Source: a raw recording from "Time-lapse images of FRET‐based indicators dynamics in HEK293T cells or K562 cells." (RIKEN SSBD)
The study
Clustered protocadherins are cell-surface adhesion proteins involved in neuronal self-recognition. Two HEK293T populations, one expressing a mouse protocadherin with the FRET donor mTurquoise2 in its ectodomain, the other with the acceptor Venus, were mixed and imaged live 24 h later (Olympus FV1000 confocal, 60x, one plane). The collection compares original with optimized linkers, and matched with mismatched protocadherin pairs.

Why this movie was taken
It is one of several recordings of the matched γB2 donor + γB2 acceptor pair with optimized linkers; donor is in EC1, acceptor in EC5, and both proteins lack the intracellular domain. Top, cyan: donor (405 nm excitation). Bottom, yellow: acceptor excited directly at 515 nm, not a FRET channel. Both panels show the same 27.6 x 7.2 µm field. 60 frames, about 1.03 s apart, 0 to 60.9 s. Between frames 10 (9.3 s) and 11 (10.4 s), a brief full-power 515 nm pulse was aimed at an undrawn 2.8 µm circle, centred about 11% from the left and 67% from the top of each panel, to bleach Venus. In this assay, donor brightening in the spot would indicate FRET there. Lightly smoothed, enlarged 3x, fixed contrast per channel, no drift or fading correction; the brightest donor pixels saturate. No EGTA.

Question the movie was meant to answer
Does donor or acceptor signal at the contact change after the pulse, where, and how does it then behave?

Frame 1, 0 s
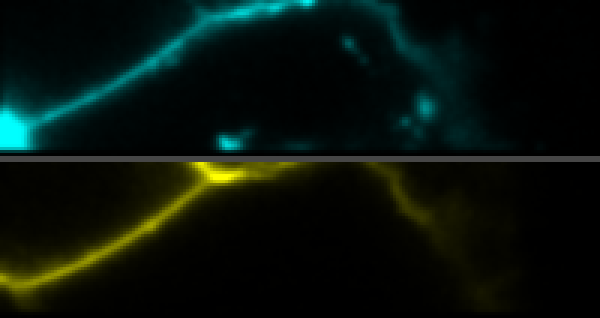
Clustered protocadherins bind identical isoforms on neighbouring cells through their ectodomains. In structures from other work, EC1–EC4 of the two partners pair head to tail in a calcium-dependent way, so a donor in EC1 should lie close to an acceptor in EC5 across a matched γB2 contact. Bound donor would then pass energy to Venus and look dimmer. Destroying Venus locally should release that quenching, while later Venus recovery would report how freely intact acceptor moves in. With the intracellular domains removed, the ectodomains do most of the work here, without cytoplasmic signalling or anchoring through the tails.

Before the pulse, the cells already share an established contact: mTurquoise2 and Venus follow the same thin, arching border, including the stretch to be bleached. This overlap places the partners together, but cannot by itself show binding or FRET. Venus is most concentrated where the border branches, whereas a saturated donor accumulation beside the lower end of the contact has no matching Venus peak, so the two pools are not matched everywhere. Donor-only puncta beneath the arch are probably secretory or endocytic vesicles, suggesting that this is the donor cell. The diffuse signal at the far end is probably membrane sloping through the focal plane.

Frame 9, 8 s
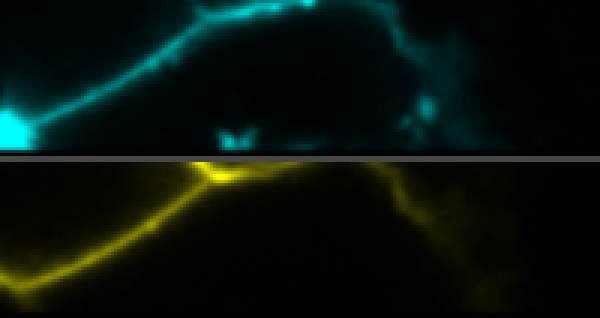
The donor cell is trafficking mTurquoise2-tagged γB2 internally while the contact itself holds steady. One elongated donor carrier beneath the arch travels toward the far descending border, covering roughly 1.5 µm in the first 3 s (about 0.5 µm/s). That directed run is probably motor-driven transport along microtubules, and it strengthens the reading of these puncta as vesicles or tubules. The carrier dims from 4 s and is gone by 7 s, most likely by leaving the focal plane; no matching flash of donor appears on the membrane to suggest fusion. A larger donor compartment deeper in the cell slowly reshapes into two lobes, while the cluster near the far border stays almost in place.

Along the contact, including the stretch to be bleached, donor and Venus keep their course and relative distribution, with no abrupt local change. This gives a quiet pre-pulse baseline, but a steady pattern does not tell us whether individual γB2 molecules are fixed or exchanging, nor whether FRET is occurring.

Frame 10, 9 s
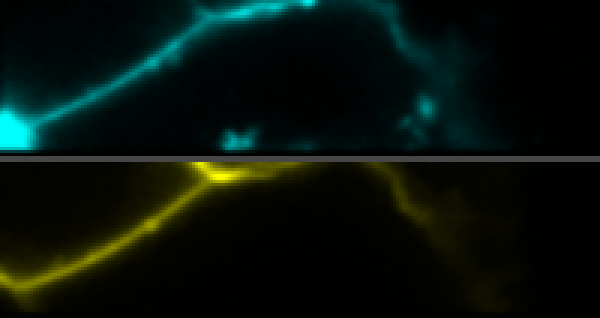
The γB2 contact is still at rest in this last frame before the pulse. mTurquoise2 and Venus hold the same course and relative distribution along the border, including the stretch about to be bleached, and the small Venus-rich spot partway up the contact and the denser pool at the branch both stay in place. Any abrupt local change in the next frame can therefore be judged against a steady baseline. The saturated donor accumulation beside the target cannot report unquenching, so the test rests on the thin contact next to it.

Inside the donor cell, the two-lobed compartment shifts its outline only slightly and its lobes remain joined, so there is no sign of it splitting into separate carriers. It is probably a flexible endosomal or Golgi-derived structure, partly cut by the focal plane. The vesicle cluster near the far border barely moves.

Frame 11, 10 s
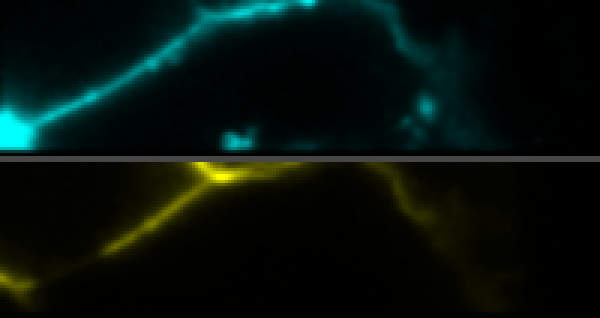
ΓB2 molecules across the target contact lose most of their working acceptor, and the donor facing them brightens. Venus falls by nearly 90% in the centre of a gap about 3.6 µm long at half depth, slightly wider than the bleaching circle, and flanking Venus dips too. The mTurquoise2 line in the same stretch brightens by about 31% without changing course, against about 3–4% beside it and no step at the branch or vesicles. The simplest reading is unquenching: donor EC1 domains had been passing energy to Venus on the opposing cell's EC5, as expected for head-to-tail trans pairing; averaged over all donor there, the transfer would be about 24%. Bleaching light can also photoactivate cyan proteins by 5–15% (PMC3072413) or turn Venus into a cyan-emitting product. In mismatched-pair recordings from the same collection, however, an equally strong Venus loss raises donor by only about 0–5%, so neither is likely to explain most of this rise.

The pulse destroys fluorescence, probably leaving the adhesive ectodomains paired. The gap still has a sharp edge toward the branch, so intact Venus has not moved in appreciably by this frame, and whether it is held by trans binding or just slow should show in the coming frames.

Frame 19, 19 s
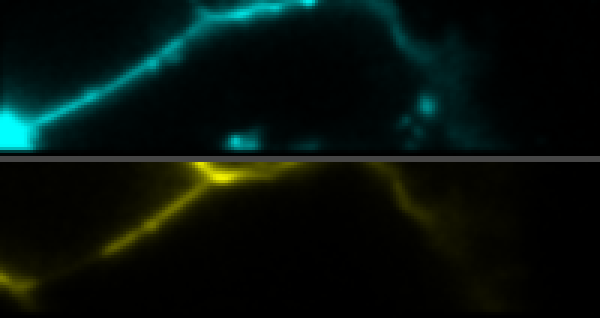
The acceptor γB2 molecules at the contact are staying put. Nine seconds after the pulse the gap is still almost empty of Venus, and its edge toward the branch is as sharp and in nearly the same place as before. A membrane protein diffusing freely at about 0.1 µm²/s would have blurred that edge by more than a micrometre, so most γB2 here is probably moving at least tenfold slower. Tail anchoring cannot explain this because the intracellular domains are missing. An ectodomain lattice is one candidate: the related γB4 forms an ordered zigzag between cells when its intracellular domain is removed (PMC11830823). But Venus gaps also stay nearly empty in mismatched-pair recordings from the same collection, so matched pairing with the donor cell is not needed for slow exchange, and cis contacts, crowding or trapping by the cell cortex are alternatives.

The mTurquoise2 facing the gap remains bright, as expected if intact acceptors are not returning, which argues against a fleeting flash. It does not show that donors are immobile, since incoming donors would meet dark acceptors too.

Inside the donor cell, the two-lobed compartment keeps shifting shape, so membrane traffic continues.

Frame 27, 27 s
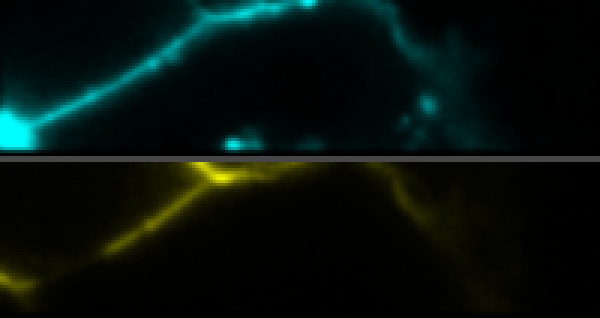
The acceptor γB2 at the contact remains almost locked in place. About 17 s after the pulse, the bleached stretch is still nearly empty of Venus, and its boundary toward the branch has neither advanced nor visibly softened. Because blurring by diffusion grows with time, this tightens the earlier limit: most molecules probably move at no more than several thousandths of a µm²/s. The gap also shows no clear rise along its length, so vesicle delivery supplies little intact acceptor on this timescale, though a small mobile fraction could go unseen.

The opposing mTurquoise2 stays bright, as expected if its partners remain dark. This persistence fits lasting unquenching but still does not rule out a stable photoproduct.

Inside the donor cell, the two-lobed compartment briefly merges, then one lobe becomes compact and brighter by 23 s while the other fades. Cargo may be sorting between connected lobes, or that lobe may simply have moved into focus; no carrier is seen leaving.

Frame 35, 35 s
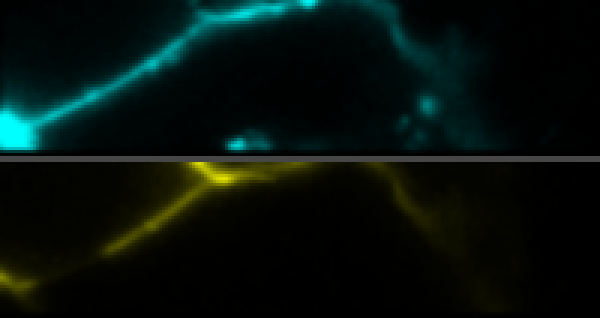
The γB2 contact remains essentially unchanged 25 s after the pulse, so its acceptor population still shows no measurable exchange. The bleached stretch has not refilled from either flank, and its boundary toward the branch remains sharp. Small concentrations of mTurquoise2 and Venus farther along the border also keep their positions, suggesting that the contact as a whole is stable, although a fixed patch can still exchange molecules. The donor facing the gap stays bright, consistent with partners that remain dark; this adds duration but does not separate unquenching from a stable photoproduct.

Inside the donor cell, the compact lobe dims by 30–31 s and partly brightens again by 35 s, while remaining attached to its dimmer neighbour. This reversible change makes one-way cargo sorting less likely than I suggested earlier; the flexible compartment is probably moving in and out of the focal plane. The vesicle cluster near the far border shifts little.

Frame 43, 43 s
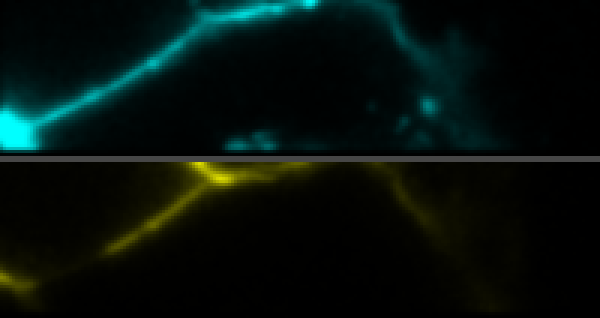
The γB2 acceptors at the contact still show no measurable exchange 33 s after the pulse. The bleached stretch stays nearly empty of Venus, with an abrupt edge toward the branch. The opposing mTurquoise2 is still raised, now by about 27% rather than 31%. Since no Venus has come back, this small loss is probably imaging wearing down unquenched donor rather than renewed energy transfer. The longer wait strengthens the case for a largely immobile acceptor population.

The donor cell's membranes keep changing close to this stable border. A small donor-rich shoulder on its side of the contact, between the target and the branch, fades gradually between 35 and about 41 s without a matching Venus change. It was probably a vesicle or shallow membrane fold that left the focal plane; fusion is possible, but no donor spreads visibly along the membrane. The compact lobe of the internal compartment instead dims abruptly, between 37 and 38 s, then stays near its neighbour's brightness. The different timing makes a single shift of focus an unlikely cause of both changes.

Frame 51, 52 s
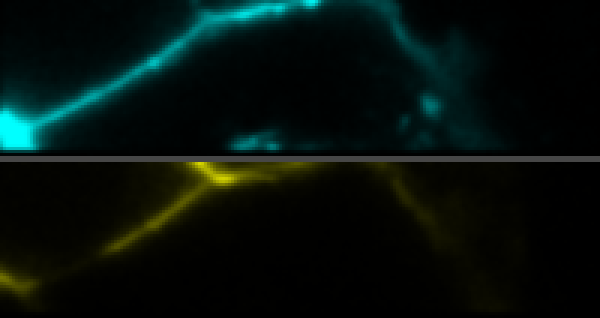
The γB2 acceptors at the contact still do not measurably exchange 42 s after the pulse. The bleached stretch remains nearly empty of Venus and its edge toward the branch has not advanced. Unbound molecules diffusing at about 0.1 µm²/s should have begun filling this 3.6 µm gap within roughly 10 s, so any freely mobile pool in the acceptor cell's membrane here must be small. Ectodomain contacts could hold γB2 at the border, but crowding or cortical trapping remain possible. The opposing mTurquoise2 is still raised by about 25%, having lost about a fifth of its initial rise while its partners stay dark, which again fits gradual imaging fade of donor.

Inside the donor cell, the two-lobed compartment keeps its form until about 49 s, then rearranges within 3 s: the upper part of one lobe comes to line up with its neighbour, leaving a compact spot beside them. This suggests a flexible tubular endosomal or Golgi-derived structure rather than two fixed sacs, but one focal plane cannot show whether the spot has detached.

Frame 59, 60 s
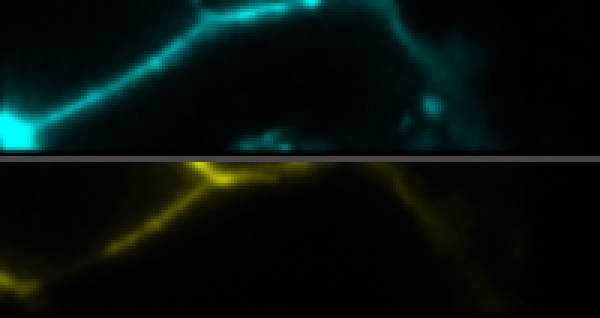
The γB2 contact nears the end of the recording with its acceptors still almost locked in place. Fifty seconds after the pulse, the target stretch remains nearly empty of Venus and its edge toward the branch is still sharp. Its slight blurring would allow most molecules no more than about a thousandth of a µm²/s. The opposing mTurquoise2 is still about 22% above its starting level, although nearly a third of the initial rise has faded without Venus returning. Donor at mismatched contacts in the same collection dims by roughly a tenth over a similar time, enough to account for this loss.

The lasting local donor rise best fits FRET lost across a head-to-tail contact, and the near absence of a rise at those mismatched contacts supports dependence on matched binding. Slow acceptor exchange is a separate matter: mismatched borders refill almost as little, so a trans lattice is only one possible restraint.

Inside the donor cell, the compact spot beside the tubular compartment creeps about 0.5 µm toward the far border. The neighbouring lobe briefly brightens at 55–56 s, then dims. The spot stays close by, so it may still be connected; either way, the donor cell's internal membranes keep moving beside an almost static adhesion.

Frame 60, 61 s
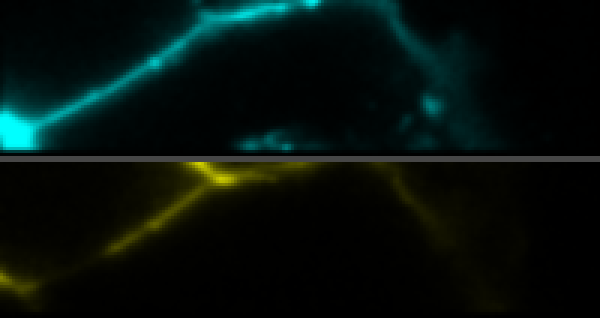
The γB2 contact does not visibly change in this last second. About 51 s after the pulse, the bleached stretch remains nearly empty of Venus between its two labelled flanks, and the mTurquoise2 opposite it is still about a fifth brighter than before the pulse. The small spot partway up the contact stays in place in both channels, so it is probably a stable cluster or fold of the paired membranes; its slight sharpening is within frame-to-frame flicker. The donor cell's internal compartment and vesicles barely shift.

The movie therefore answers its question with a local donor rise and Venus loss that both last to the end, the donor rise having partly faded. They are best explained by lasting loss of FRET across a contact whose acceptors scarcely exchange. It does not show whether donors exchange or whether trans pairing itself is what holds the acceptors, and slow turnover over minutes remains possible.

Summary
Clustered protocadherins bind matching isoforms on neighbouring cells. In structures from other work, EC1–EC4 pair head to tail (PMC5106212), which would place donor in EC1 near acceptor in EC5. From 0 to 9 s, mTurquoise2-γB2 and Venus-γB2 share a steady cell border. Meanwhile a donor carrier runs about 1.5 µm inside the cell before disappearing, probably out of focus. By 10 s, just after the pulse, γB2 along about 3.6 µm of contact has lost most of its Venus fluorescence and the donor opposite has brightened by about 31%, as expected if paired donors had been passing energy to Venus. Bleaching probably leaves the adhesion itself intact. Through 61 s the gap barely refills and its edge toward the branch stays sharp. The donor rise holds until about 30 s, then eases to about 20%, probably through imaging fade. Most acceptor γB2 there therefore scarcely exchanges, even without its intracellular domain. Ectodomain contacts could hold it, though crowding or cortical trapping may contribute. The donor cell's internal compartment keeps changing shape, so its membranes remain active beside this static contact.

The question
Both signals change at the targeted contact: between 9 s and 10 s Venus falls by nearly 90% and mTurquoise2 rises by about 31%. The donor rise follows the gap; the far border, branch and vesicles show no comparable step. At 19, 27, 52 and 61 s the gap is still nearly empty and its donor still raised, though by only about a fifth at the end, while imaging slowly fades the unbleached Venus. The movie clearly answers whether, where and for how long the signals change. Alone it cannot prove FRET, since a cyan-emitting Venus product or photoactivated donor could mimic it. Companion recordings make both unlikely as the main cause: two matched replicates rise by about 28–35%, but three mismatched contacts, bleached as strongly, rise by only about 0–5%. Donor-only and Venus-only bleaching would complete the controls.

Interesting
1. Acceptor γB2 hardly moves without its intracellular domain, as the gap's sharp edge shows for 51 s. I am confident of the slow exchange but not of its cause. The related γB4 forms an ordered zigzag between cells when its intracellular domain is removed (PMC11830823), so a lattice is plausible; yet Venus also refills poorly at mismatched contacts, so pairing with the donor cell is not required. Bleaching contact-free membrane, adding EGTA, or disrupting cis interfaces would separate binding from crowding; bleaching mTurquoise2 would test donor mobility.

2. A dense donor accumulation beside the target lacks a matching Venus peak, while Venus concentrates at the branch. γB2 may collect in unpaired membrane folds, internal stores or contacts between like-labelled cells. The mismatch is clear, its cause uncertain. Z-stacks, surface-only labelling and electron microscopy could distinguish these.

3. A small spot partway along the contact contains both proteins and keeps its place, with donor standing out more by 61 s. It could be a paired cluster or a membrane fold. I am fairly sure it persists, but unsure of its nature. A membrane dye, super-resolution imaging and bleaching the spot itself would help.

